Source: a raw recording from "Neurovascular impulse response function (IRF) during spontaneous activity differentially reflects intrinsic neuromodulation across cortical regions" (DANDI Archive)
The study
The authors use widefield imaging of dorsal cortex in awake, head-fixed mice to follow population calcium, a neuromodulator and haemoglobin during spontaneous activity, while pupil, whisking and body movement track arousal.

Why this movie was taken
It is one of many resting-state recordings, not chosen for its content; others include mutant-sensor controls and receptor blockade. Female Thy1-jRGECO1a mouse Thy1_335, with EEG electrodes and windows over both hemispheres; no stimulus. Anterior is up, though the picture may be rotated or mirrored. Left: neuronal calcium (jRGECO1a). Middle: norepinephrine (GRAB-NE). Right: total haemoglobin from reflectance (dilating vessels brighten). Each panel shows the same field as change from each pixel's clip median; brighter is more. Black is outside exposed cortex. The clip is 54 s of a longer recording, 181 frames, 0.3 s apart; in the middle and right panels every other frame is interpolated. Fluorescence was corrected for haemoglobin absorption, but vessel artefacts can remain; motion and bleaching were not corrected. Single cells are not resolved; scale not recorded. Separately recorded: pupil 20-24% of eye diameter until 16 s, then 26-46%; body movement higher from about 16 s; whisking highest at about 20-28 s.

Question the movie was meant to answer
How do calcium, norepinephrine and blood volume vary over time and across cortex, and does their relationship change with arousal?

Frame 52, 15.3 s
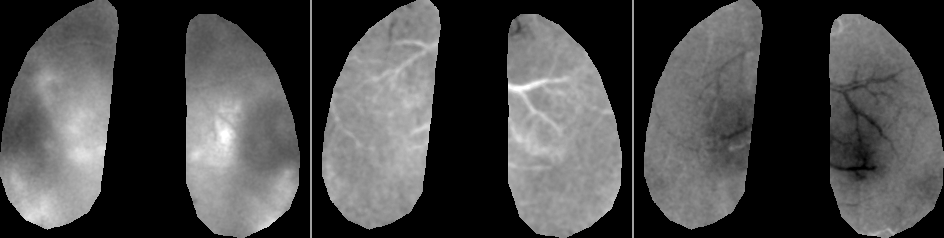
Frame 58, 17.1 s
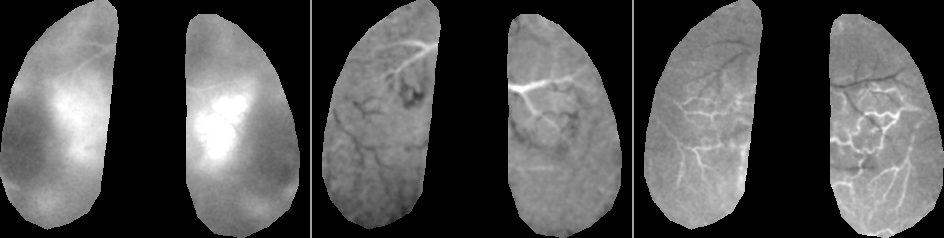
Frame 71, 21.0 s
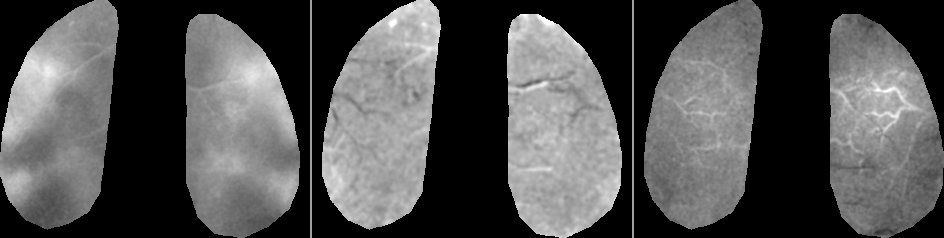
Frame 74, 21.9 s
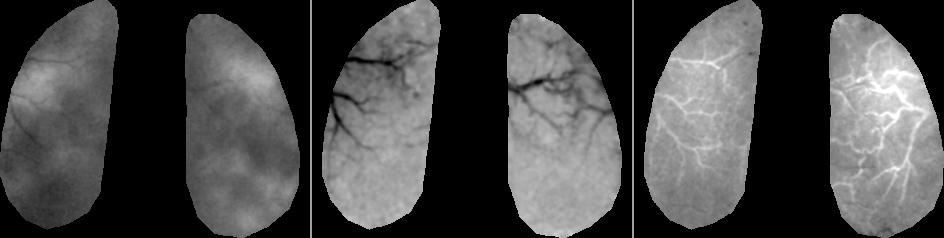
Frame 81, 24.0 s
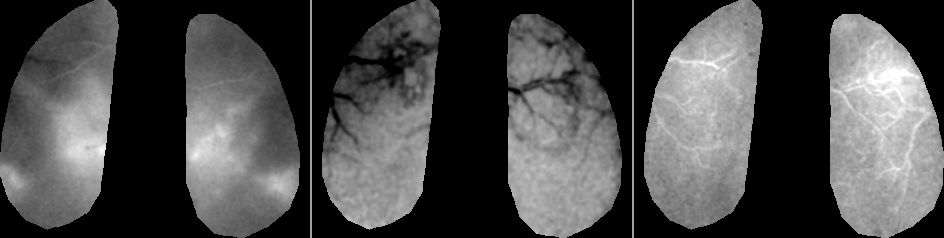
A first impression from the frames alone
Dilation may start at opposite ends of the arterial tree: pial arteries first at arousal onset, tissue first after local bursts. Seen: at the first arousal transition the winding pial arteries gain haemoglobin signal while the tissue between them is only modestly raised (16.8 s). At 35.4 s, about 0.9 s after medial firing began to build, medial tissue is already a diffuse bright disc, and the pial loops stand out most around 36.0-36.6 s. At 47.4 s tissue at the intense posterolateral focus has gained blood volume while its own pial artery is only starting to fill; that artery is widely dilated by 48.0 s. Known: local activity can dilate deep arterioles and capillaries first, with the signal conducted back to the surface, whereas neuromodulatory or autonomic drive could act on pial arteries directly. Inference: two routes of vascular control may be separable by dilation order in one recording. Caveats: haemoglobin is sampled every 0.6 s, and thick vessels have a larger signal than tissue, so apparent order depends on contrast.

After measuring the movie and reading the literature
No swap in arterial filling order is seen
In a resting mouse becoming active, surface brain arteries and the tissue between them began gaining blood together in the two events large enough to time, and most of the apparent swap in order comes from showing each pixel relative to its own median.

Dilation can arise inside active tissue and pass back to surface arteries, or act on surface arteries themselves. The first reader saw arteries filling first when a mouse became active near 16 s (E1), but tissue filling first near 35 s (E2) and 47 s (E3).

What cannot be settled comes first. E2 is too weak to resolve a lag below about 0.3 s. All three events include movement, so arousal and local bursts are not separate classes. In E1, one set of medial arteries, chosen from E2, reaches half-rise about 0.13 s before tissue (11 of 13 tiles), against my reading; two other sets give -0.004 and -0.067 s, with intervals crossing zero.

The proposed change of starting end is nevertheless not supported. At 25% of the E1 rise, closest to the start, the three sets give +0.033, -0.027 and +0.049 s: no arterial lead. In E3 half-rise delays are +0.004, -0.002 and +0.011 s, although inserted leads of 0.2-0.3 s were detected. At the E3 focus artery stands at 67% of its peak and surrounding tissue at 68%, tissue at the focus itself 73%. In posterolateral cortex tissue is even ahead in E1.

The pictures mislead because each pixel is shown relative to its clip median. Medial tissue begins 2.0 uM low; a 2.80 uM rise by 16.8 s brings it only to mid-grey. By 35 s it is still raised by 1.63 uM, and just 0.21 uM of the 'disc' is new. Removing each event's own baseline shows loops over a diffuse rise in 3 of 3 events. A synthetic zero-lag movie reproduces artery contrast in all three and the maps of E2 and E3, though E1 only partly (r 0.47). Display processing could therefore create most of the impression, and interpolation adds only even frames, which I did not use.

In other movies 7 of 8 events have delays within 0.03 s; the eighth, in 839, is artery-first by 0.12 s, with vessel-edge pairs suggesting movement. These were not sorted by trigger.

Retrograde pial dilation is known (PMC7481125), as are compartment responses to locomotion (PMC11931294). The record does not mention dilation order; the paper was not found. Seen: near-simultaneous onset in the two events that can be timed. Untested: mechanism, deep vessels, and lags under about 0.1 s. Two-photon diameters or the 10 Hz source data would decide the residual E1 lead.

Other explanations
(a) Two routes with reversed starting order: requires artery-first in E1 and tissue-first in E2 and E3. Start (25%) shows no arterial lead in E1; E3 is 0 to +0.011 s with three masks; E2 is untestable. About 5%.
(b) Same start, but arteries climb slightly faster in the middle of E1: one of three masks excludes 0 at half-rise, another at 75%. About 15%; not a swap of starting point, and could come from selecting strongly rising arteries or from 0.6 s interpolation of a multi-step rise.
(c) A lag under about 0.1 s or in deep vessels: not excluded, as widefield reflectance favours superficial cortex (established knowledge).
(d) Mixing of vessel light into tissue curves: tissue over 6 px away gives E1 +0.041 s (-0.17 to 0.11), E2 -0.146 s (-0.21 to 0.02), E3 -0.022 s (-0.04 to 0.03); E2 then leans artery-first, against the reader. Mixing is not eliminated.
(e) Event classes are confounded: E2 has movement 4.8 mV and pupil 43%; E3 has movement 5.6 mV and pupil 34% rising to 40% (caption); E1 has medial calcium rising at 15.0 s.
(f) Movement: vessel-edge pairs near 46.2-47.4 s in E3; displacement was not measured.

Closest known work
PMC7481125 (opened, passages read): stimulus-evoked dilation travels retrogradely along pial arteries of awake mice at about 1.15 mm/s, sampled every 0.023 s. Same: order along the arterial tree. Differs: whisker stimulus, diameter, no arousal comparison.
PMC11931294 (opened, passages read): locomotion-evoked haemoglobin in pial artery, vein, parenchyma and draining vein. Same: compartments at movement onset in widefield imaging. Differs: no swap of order in the passages read.
PMC6286957, PMC7935492, PMC7556878: abstracts in search listings only, not opened; pial/penetrating dilation, capillary-initiated retrograde dilation, locomotion-driven arterial dilation.
Left as new: nothing established.

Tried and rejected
The Sato artery mask was empty and replaced. Posterolateral E2 fractions were discarded because tissue did not rise. Low-amplitude E2 tiles were excluded; with all included the zero-shift E2 delay read -0.15 s. The 'arteries picked in E2 but not E1' mask has only 4 tiles (half-rise -0.234 s in E1) and is not relied on. The larger arterial share in E1 versus E3 (p=0.0017, non-independent tiles) disappears with the E3 mask and is withdrawn. Corrected from my first draft: pupil in E3 is 34% rising to 40%; the movement picture cited for 839 was another event, now checked at 39 s; E1 zero lag is no longer claimed independent of mask.

